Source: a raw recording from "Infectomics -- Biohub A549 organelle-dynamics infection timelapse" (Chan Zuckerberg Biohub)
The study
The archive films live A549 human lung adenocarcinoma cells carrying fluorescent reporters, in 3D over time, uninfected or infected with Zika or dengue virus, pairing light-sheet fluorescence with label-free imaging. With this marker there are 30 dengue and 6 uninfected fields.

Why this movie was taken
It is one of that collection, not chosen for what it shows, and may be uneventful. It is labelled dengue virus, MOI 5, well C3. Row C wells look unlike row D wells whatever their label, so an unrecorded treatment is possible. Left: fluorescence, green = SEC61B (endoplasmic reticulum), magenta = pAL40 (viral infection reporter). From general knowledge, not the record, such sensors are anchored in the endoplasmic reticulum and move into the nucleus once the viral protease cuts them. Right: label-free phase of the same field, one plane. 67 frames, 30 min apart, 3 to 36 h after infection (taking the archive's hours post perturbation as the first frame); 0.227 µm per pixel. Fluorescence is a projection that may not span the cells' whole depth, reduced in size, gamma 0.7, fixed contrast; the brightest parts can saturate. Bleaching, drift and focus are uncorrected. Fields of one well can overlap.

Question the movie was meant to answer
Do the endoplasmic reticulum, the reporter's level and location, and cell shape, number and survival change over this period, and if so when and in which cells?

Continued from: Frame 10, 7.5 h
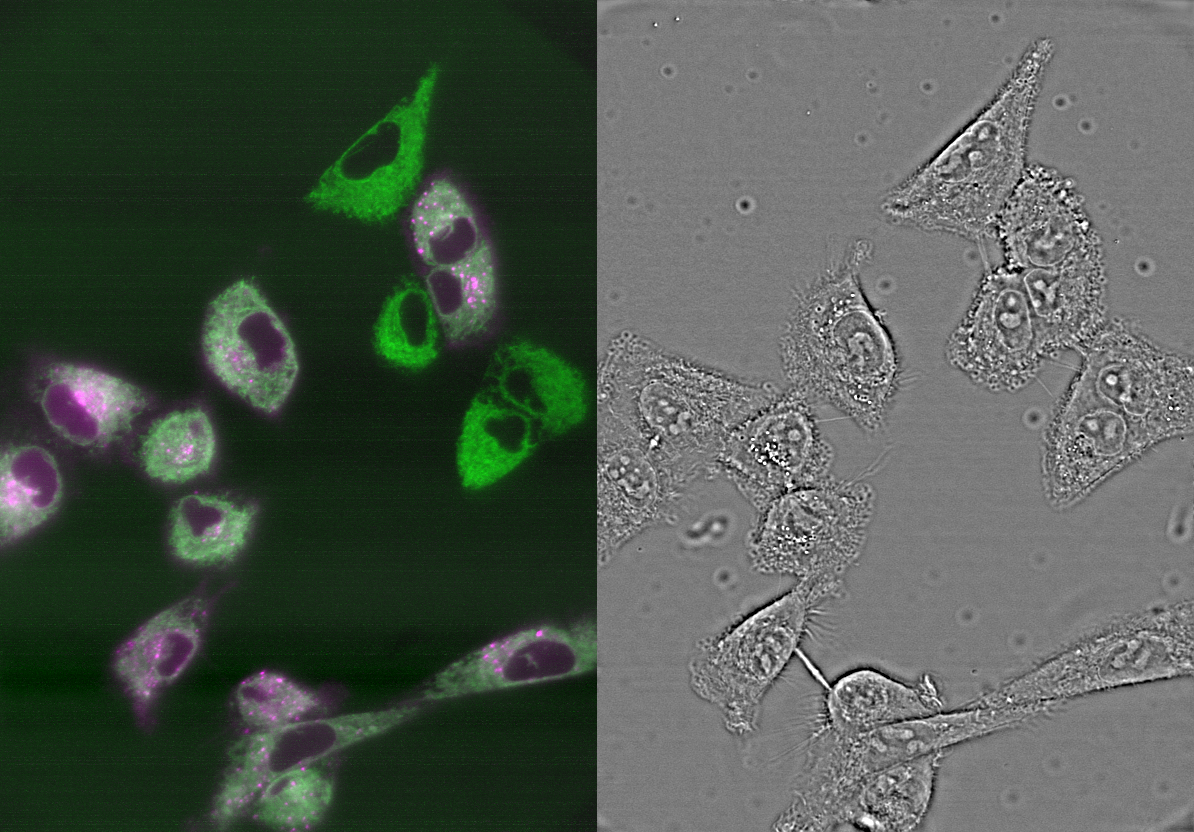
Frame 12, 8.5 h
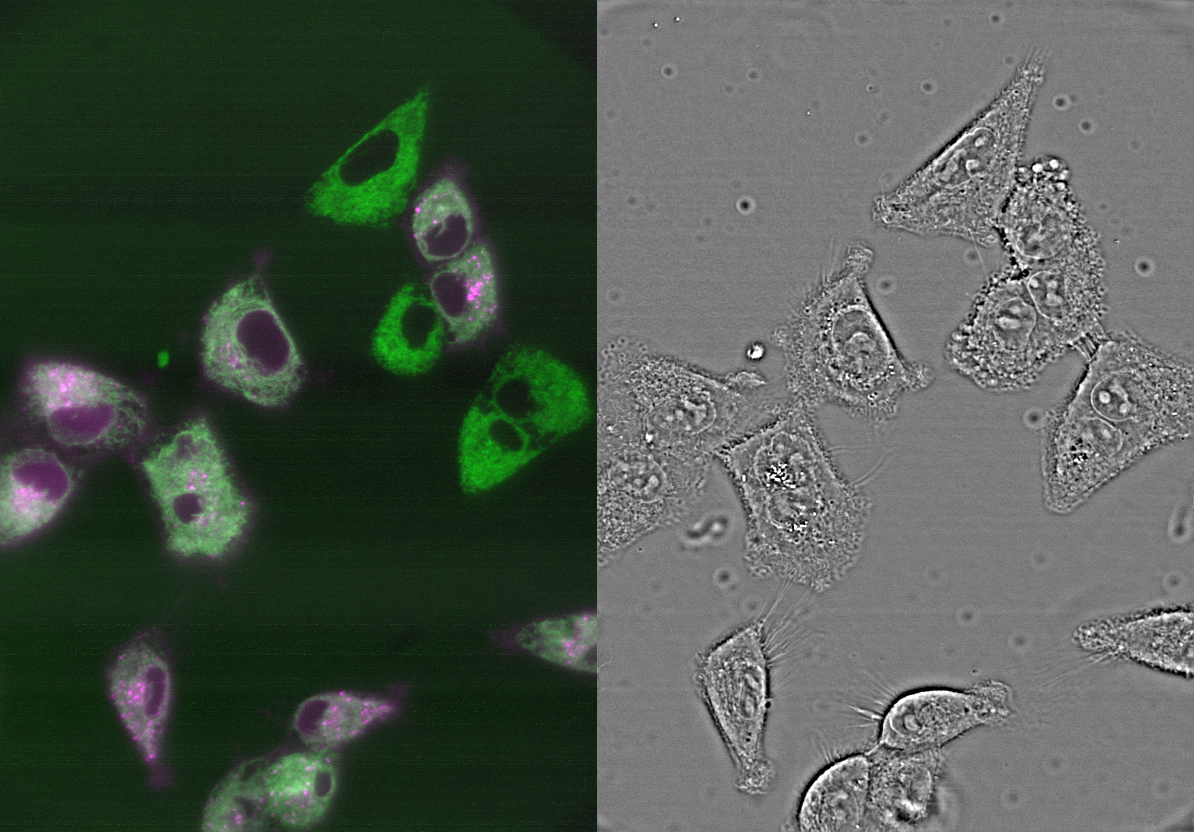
The sister cells are completing division with different outcomes. The lower pair has lost its intercellular bridge: it still spanned the gap at 8.0 h, but by 8.5 h only a short stub and fine fibres remain, so abscission or breakage has probably separated them. Both sisters are now elongated, with pAL40 reaching the tips.

The middle pair, two distinct ER territories at 8.0 h, now share one outline with continuous SEC61B and apparently two nuclei. That suggests furrow regression into a binucleate cell, although tightly overlapping sisters would look similar; virus-driven fusion is a less likely guess.

The two long cells lose contact by 8.0 h and recoil apart, the right-hand one trailing retraction fibres, so the process joining them was under tension. The left-hand one, the original spindle cell, then rounds into a compact, phase-bright body beside the bottom cell and starts to slip out of the field; its ER is still reticular, so lost anchorage explains this better than death. One upper-cluster cell grows a patch of surface blebs but keeps its nuclear envelope and attachment. Nuclear pAL40 remains modestly raised in the left-edge pair without clearly increasing, so protease activity is still unproven.

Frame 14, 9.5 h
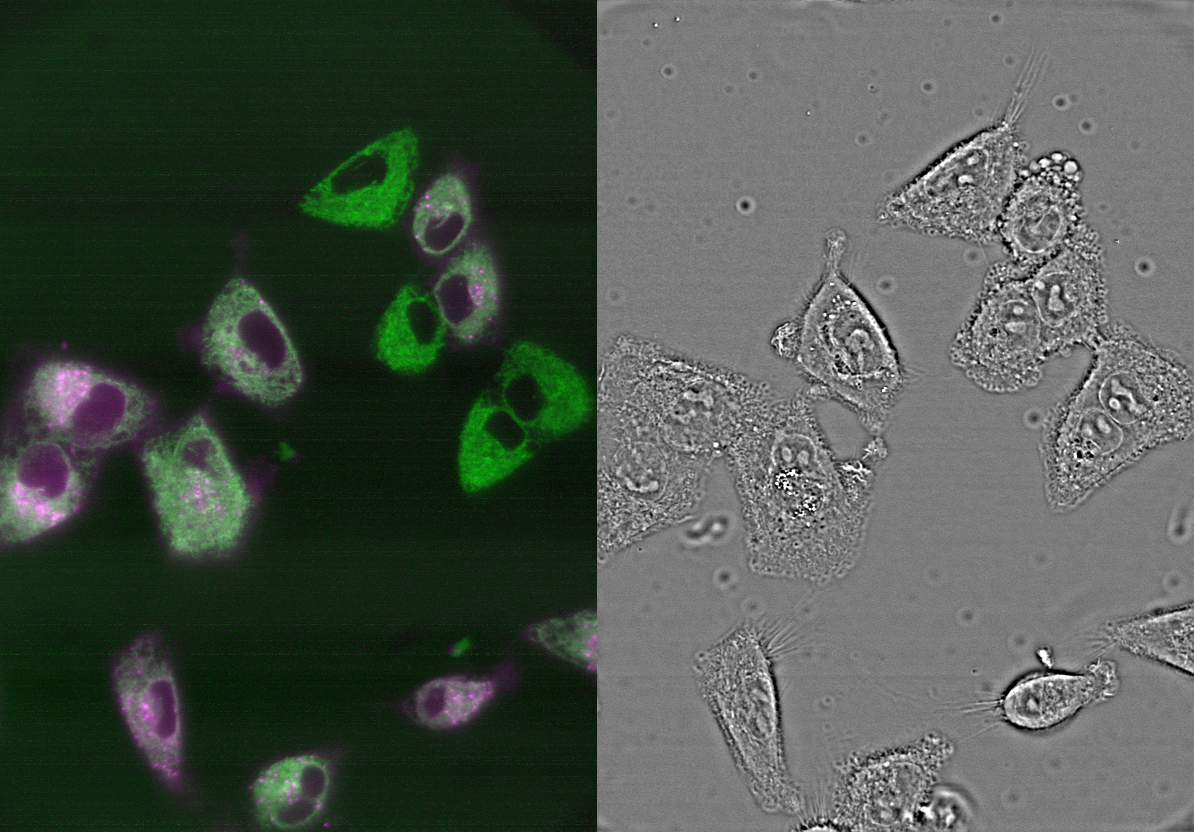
The cells are settling into new contacts while edges retract elsewhere. The left-edge sisters continue their post-mitotic spreading and by 9.5 h form a flat, nearly continuous patch with the middle cell. Their ER extends as fine tubules toward the shared borders, with pAL40 still clustered beside rounder nuclei.

The middle cell keeps one outline and one continuous ER, so the former pair has not separated. However, only its upper nucleus remains clear. The lower profile shrinks at 9.0 h and is then lost beneath SEC61B signal and puncta, so whether it is binucleate is less certain than I suggested; ER covering the second nucleus could hide it.

The lower right sister breaks from its bottom neighbours after 9.0 h and shortens into a compact body, trailing fibres, while its sister broadens. The rounded spindle cell leaves the field, so one cell is lost from view here by migration, not death. The uppermost sensor-negative cell withdraws its tip, leaving long retraction fibres. Its neighbour's blebs enlarge, but its nuclear envelope stays intact, so stress is possible and death unproven. Nuclear pAL40 in the left-edge sisters falls back by about a quarter, as a transient post-mitotic pool would and accumulating cleaved reporter would not.

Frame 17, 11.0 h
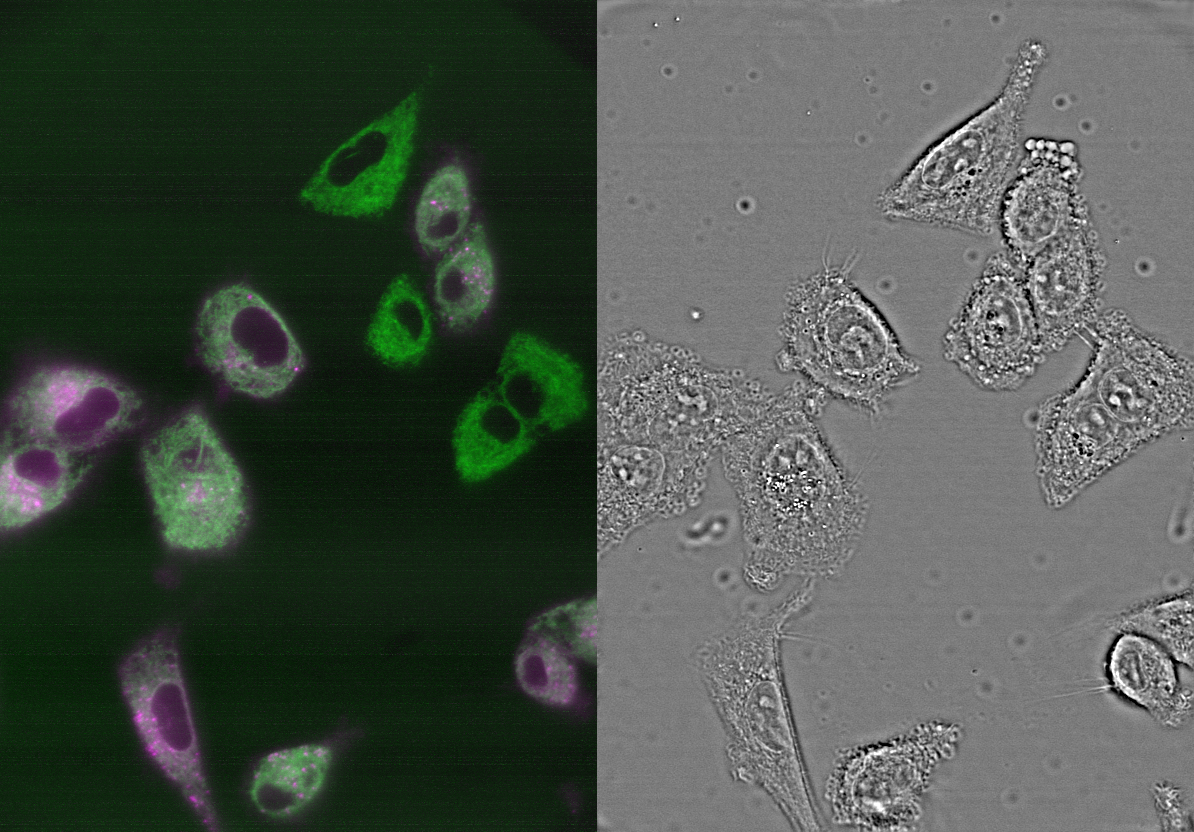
The cells are still relocating and reusing old attachments. The compact lower right sister rounds up by 10.0 h and travels to the neighbour at the right edge, where it settles by 11.0 h, trailing fibres. Its nuclear outline is lost beneath SEC61B and pAL40 signal at 10.5 h, but a single nucleus is clear again at 11.0 h, so this was probably rounding with ER over the nucleus, not division. Its sister lengthens at both ends, its upper tip reaching toward the middle cell.

The uppermost sensor-negative cell re-extends between 10.5 and 11.0 h along its old retraction fibres, with ER following into the new tip. The cell facing the cluster instead withdraws its long process and broadens.

In the middle cell, SEC61B strands cross the one visible nucleus, perhaps folds or overlying ER. A second nucleus has not reappeared, further weakening the binucleate reading. The blebbing cell remains attached. In the lengthening sister nuclear pAL40 falls by about a fifth, and relative to the cytoplasm from about 0.7 to 0.6, as the nucleus enlarges, so the post-mitotic rise is fading and gives no sign of cleavage.

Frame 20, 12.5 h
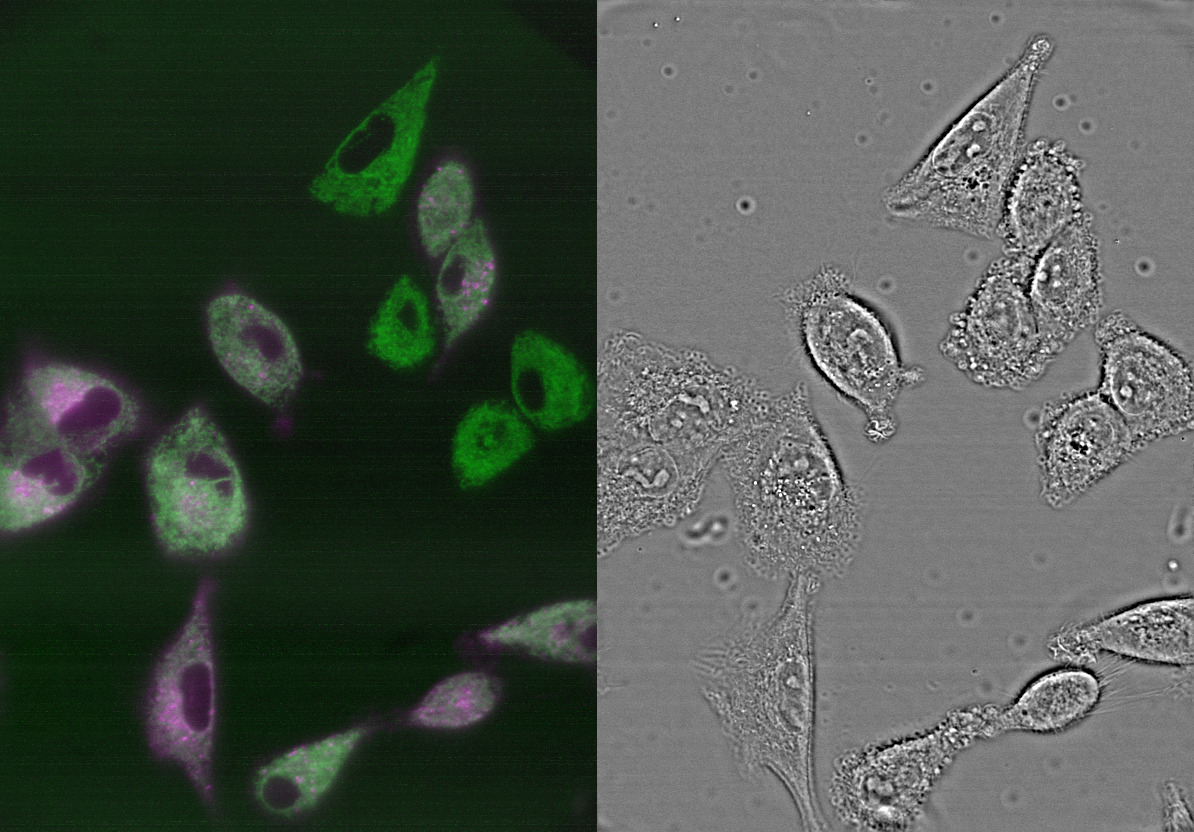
The compact lower right sister reverses direction. By 11.5 h it pushes out a process containing pAL40 but little SEC61B, by 12.0 h it has stretched behind it, and by 12.5 h it has left the right-edge neighbour, trailing fibres, and meets a protrusion from the bottom cell. This front-first sequence fits active repolarisation, and again places some pAL40 beyond the ER.

The middle cell now shows two ER-free compartments separated by a sharp SEC61B-lined strand. I discounted binucleation too strongly: two closely apposed nuclei are plausible again, although one deeply folded nucleus would look similar.

The cell facing the cluster narrows and thickens, while the sensor-negative pair contracts apart. ER signal covers much of the lower partner's nucleus, probably because the cell is rounder, though early mitosis is possible. The large blebs on the upper-cluster cell have receded, arguing against progressive death. Nuclear pAL40 shows no clear rise, so infection remains unreadable.

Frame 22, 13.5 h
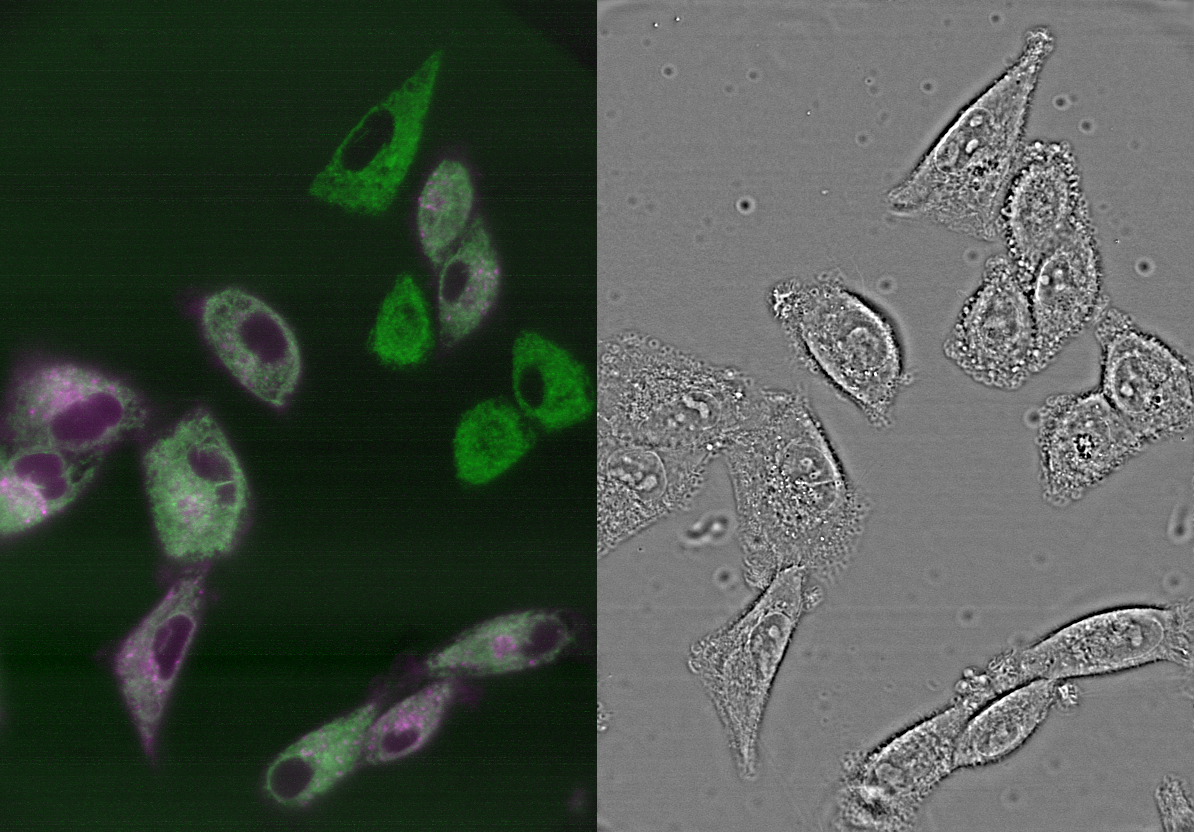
The lower cells are joining into a chain as the compact sister gives up its rounded form. It draws in against the bottom cell by 13.0 h, then flattens along that cell's flank by 13.5 h, while the right-edge neighbour advances to meet both. With flattening, its nucleus is clear again and pAL40 gathers beside it. A similar compact pool in the right-edge cell suggests a Golgi or endosomal cluster.

Its former sister retracts its long tail but keeps its upper contact. A fine SEC61B line now crosses that nucleus, probably an envelope fold as the cell shortens. The middle cell's sharper septum persists throughout, with a matching line in phase, so a stable partition, either two apposed nuclei or a deep fold, is more likely than passing ER overlap.

The lower sensor-negative partner stays flat and undivided, weakening my early-mitosis suggestion. Nuclear pAL40 shows no convincing rise and the ER remains reticular, so infection is still unreadable.

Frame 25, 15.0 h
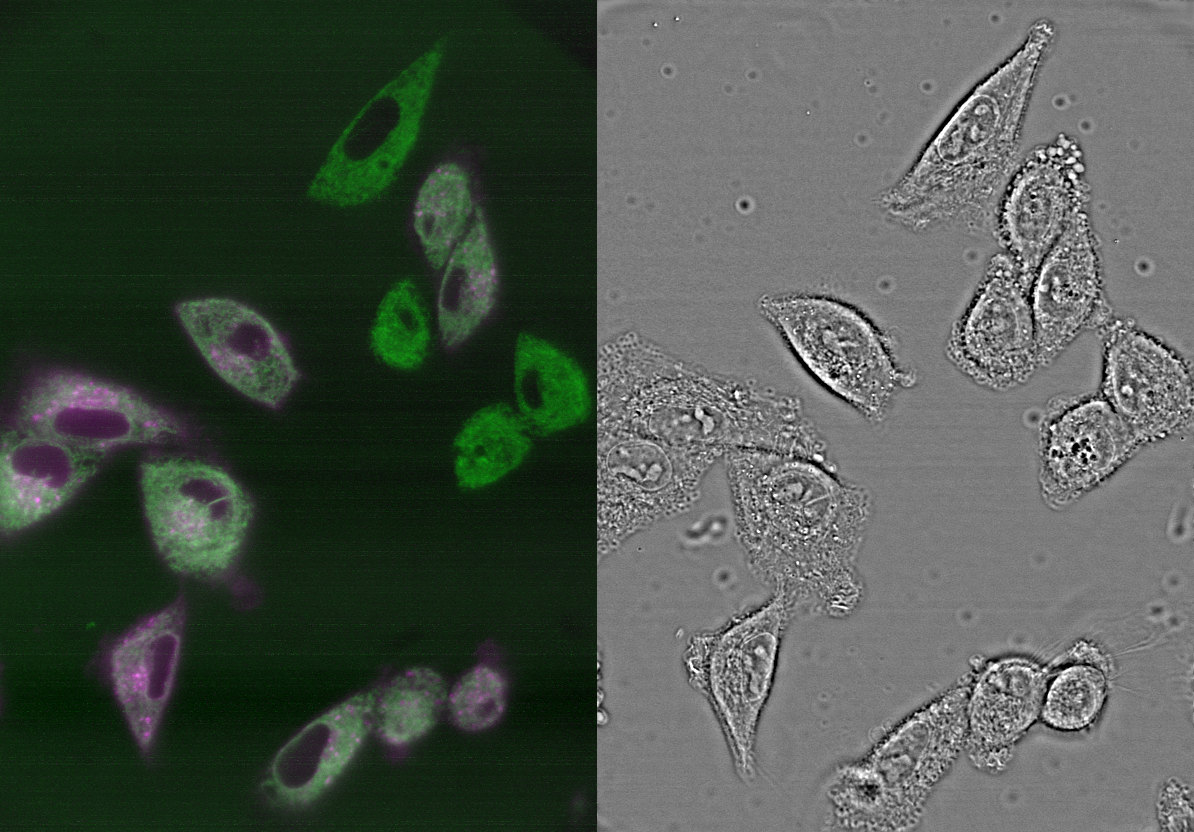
The right-edge cell collapses abruptly. It slides over the former compact sister by 14.0 h and is still long with a clear nucleus at 14.5 h, yet by 15.0 h two rounded bodies sit beside the bottom cell. From ER and pAL40 levels, the inner one is probably the right-edge cell, recoiled along its long axis and leaving retraction fibres; the outer, more pAL40-rich one is probably the sister. SEC61B now obscures the inner cell's nucleus, so early mitosis, adhesion loss and stress all remain possible. Neither is fragmenting.

In the lower sensor-negative cell, the central granules enlarge and become more conspicuous, and by 15.0 h small holes open in its SEC61B, suggesting vacuoles or lipid droplets displacing the ER. Infection cannot be read in this cell.

The middle cell loses its contact with the elongated lower sister by 14.0 h, then rebuilds it with a pAL40-containing, SEC61B-poor process. Its nuclear septum persists. The left-edge sister extends along its upper border. Nuclear pAL40 shows no convincing rise.

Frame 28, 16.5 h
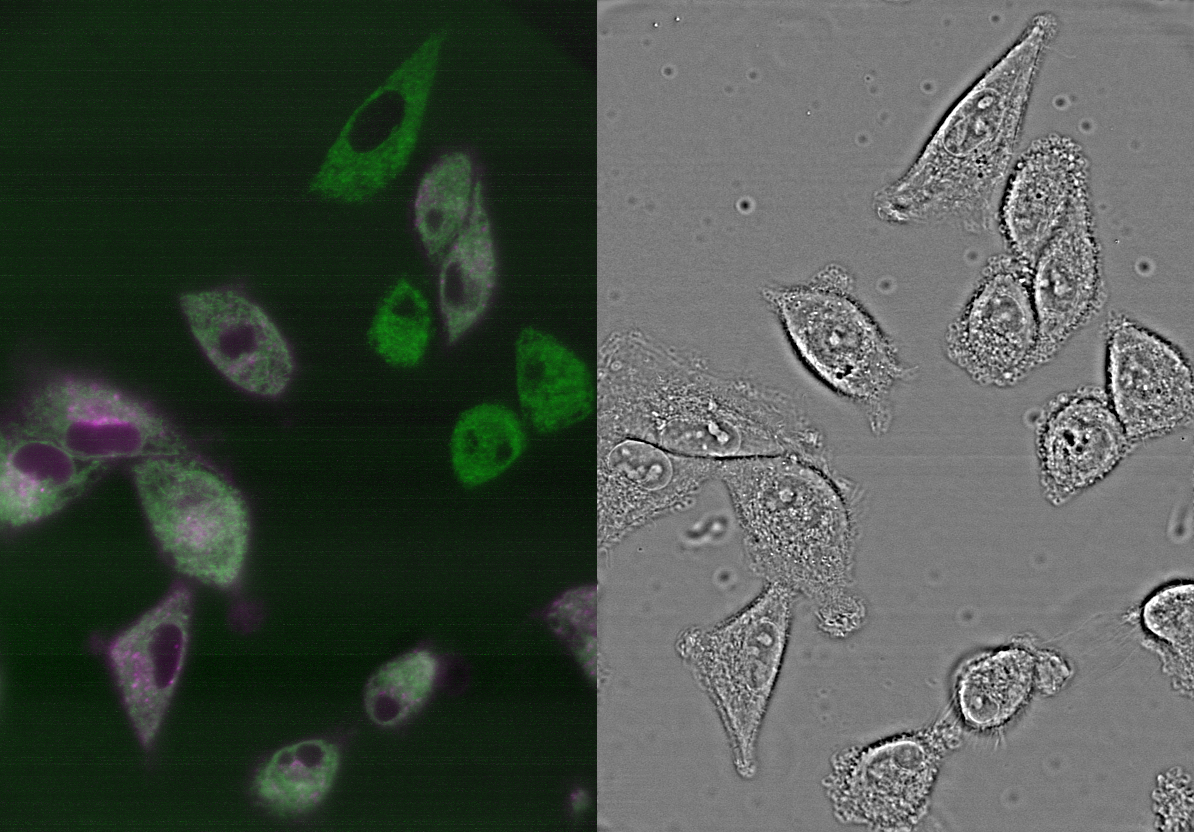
The two collapsed cells recover and crawl away, so the rounding at 15.0 h was reversible adhesion loss rather than death. The pAL40-rich outer cell leaves first, moving along the retraction fibres to the right edge by 16.0 h and spreading there against another cell by 16.5 h. The inner one stays round against the bottom cell until 15.5 h, then detaches behind a pAL40-containing, SEC61B-poor protrusion. By 16.5 h it has lengthened, with one clear nucleus at its rear, which argues against the early mitosis I considered.

The bottom cell shortens and its long nucleus becomes two-lobed, with SEC61B in the cleft, probably folding as tension is released. The middle cell's nuclear septum persists to 16.0 h, then is obscured by ER. The upper-cluster cell's blebs disappear by 16.5 h, further weakening a death reading.

The left-edge sisters' nuclear pAL40 stays level, at about two-thirds of its post-mitotic peak or less, while the upper one's puncta gather into a juxtanuclear crescent. In U2OS cells carrying a comparable ER-anchored dengue reporter, nuclear signal starts rising about 8 h after infection and is half-maximal at about 14 h [PMC9640912], so the lack of a rise here by 16.5 h argues against substantial viral protease activity in these cells.

